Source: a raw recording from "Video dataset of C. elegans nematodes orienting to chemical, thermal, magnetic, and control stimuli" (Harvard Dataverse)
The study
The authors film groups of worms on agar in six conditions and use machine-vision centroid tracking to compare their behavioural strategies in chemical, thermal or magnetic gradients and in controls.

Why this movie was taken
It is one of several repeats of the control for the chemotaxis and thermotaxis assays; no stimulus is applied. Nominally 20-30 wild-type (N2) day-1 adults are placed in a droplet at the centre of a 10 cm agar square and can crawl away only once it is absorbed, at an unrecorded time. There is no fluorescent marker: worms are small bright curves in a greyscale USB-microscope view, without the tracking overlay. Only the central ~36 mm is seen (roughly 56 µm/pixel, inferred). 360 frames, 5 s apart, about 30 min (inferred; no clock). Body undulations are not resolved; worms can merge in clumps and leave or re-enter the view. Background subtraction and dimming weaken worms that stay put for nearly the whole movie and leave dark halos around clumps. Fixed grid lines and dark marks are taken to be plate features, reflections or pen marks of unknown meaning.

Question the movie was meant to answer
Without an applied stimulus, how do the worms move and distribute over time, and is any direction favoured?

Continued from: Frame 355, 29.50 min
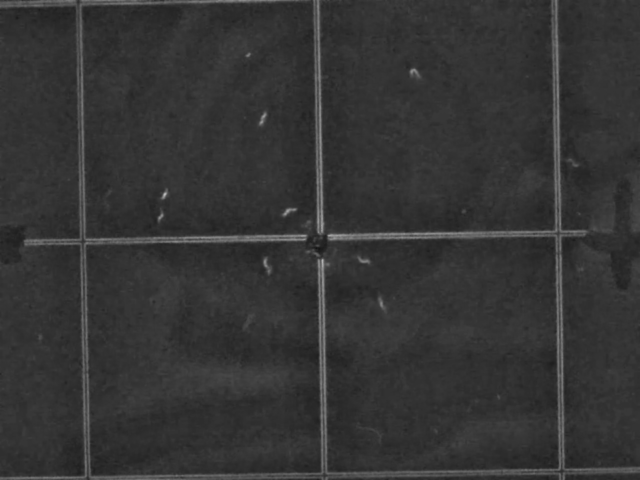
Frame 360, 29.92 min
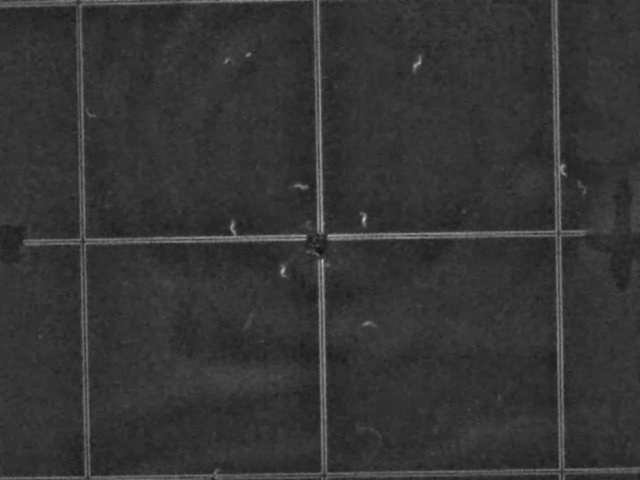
The population is still searching both near and far, as several worms arc or turn around the old release site, within about 5.5 mm. One there moves outward, nearly stalls with its body in a V at 29.67 min, then runs off at roughly a right angle, the clearest view so far of a steep bend preceding a new heading. Another skirts the site at 0.3 mm/s.

Farther out, two worms that began close together part: one arcs inward from 9 to 5 mm, while the other runs out to nearly 15 mm. The hairpin-bent worm first comes inward, then retraces its path for 15 s, probably a reversal, though head and tail are unresolved.

About ten worms remain visible, two near one margin and at least one probably having re-entered. All quarters are occupied. The half that was crowded at 27.00 min now holds only about half of them, although most lie on one side of the line at right angles to that division. Across the movie the skew changed in strength but rarely in side: the same half held most of the free worms in nearly nine tenths of the frames from about 8 min on. That is a lasting lean, but it comes from a few worms seen again and again, so it does not establish a favoured heading.

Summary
Each worm crawls by passing body bends along its length and searches by mixing forward runs with reversals and turns. From other work, sensory neurons and interneurons set how often it turns.

For the first several minutes nearly all the worms stayed in one mass at the release point, probably held by the droplet's surface tension, although their bodies kept pushing outward; one early leaver shuttled, then ran out of view soon after 1.25 min. Two bodies broke clear near 6.0 min but were back by 6.25 min, and two were free by 7.50 min. Leakage was intermittent until the clump opened from about 14 min, probably as the liquid was absorbed. The strand tying an off-centre tangle to the core broke up near 19.17 min, and the clump had essentially dissolved by 22.50 min.

Free worms ran at roughly 0.2-0.3 mm/s but often turned back, so the population alternately gathered and spread. About sixteen were visible at 26.34 min. By 27.00 min none clearly lay within 2 mm of the core, yet some soon returned. About ten remained in view at 29.92 min, near and far.

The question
The movie answers this partly. It shows clearly how the worms move: they are held, then released in bursts, then search by runs and reorientations with frequent returns (0.00, 16.34, 19.84, 22.50 and 29.92 min).

It does not show an even distribution. From about 8 min on, roughly 70% of free-worm sightings fell in one half of the field, which held the majority in nearly nine tenths of the frames, without a break from about 22.7 to 28.2 min; most departures that could be followed crossed the two margins on or next to that side. Yet headings were mixed, worms ringed the core at 22.17 min, and by 29.92 min that half held only about half of them. Successive frames show the same few worms, so the lean may be chance, an effect of where the film first broke, or a weak unintended cue. Three other control repeats differed, one leaning the same way, one the opposite way and one little, so no favoured direction common to the controls is established. In other work, single worms without a stimulus can keep a direction for tens of minutes, but headings did not agree between worms on the same plate [PMC3818405]. Few worms, exits and re-entries, and the late release limit the test; pooling the repeats would be stronger.

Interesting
First, release was cyclic: the clump splayed at 9.33 min and 14.33 min but was tight again at 11.25 and 15.42 min. Competition between muscle force and a thinning meniscus could explain this; I am moderately confident. Varying droplet volume or humidity, or adding surfactant, while filming the water's edge would test it.

Second, free worms repeatedly came back to the release site, some from more than 10 mm away (13.1, 17.59, 21.25 and 24.59 min). The returns are clear, but their cause is not: local search with high turning is likeliest, with moisture or worm-derived cues possible. Compare tracks with random-walk simulations, and release single worms on clean or worm-conditioned agar.

Third, worms stayed in contact well beyond the droplet, including a pair 5-6 mm out at 20.75 min, and one pair lay side by side for some 20 s, and in contact for about 30 s, from 21.42 min. Carried water films are plausible, because surface tension is known to hold colliding worms together on agar [PMC6379388]; chance collisions or, less likely in N2, social or mating-related attraction might also act. Confidence is low. Higher-resolution filming of rinsed, blotted worms, with npr-1 mutants and sex checked, would separate these.

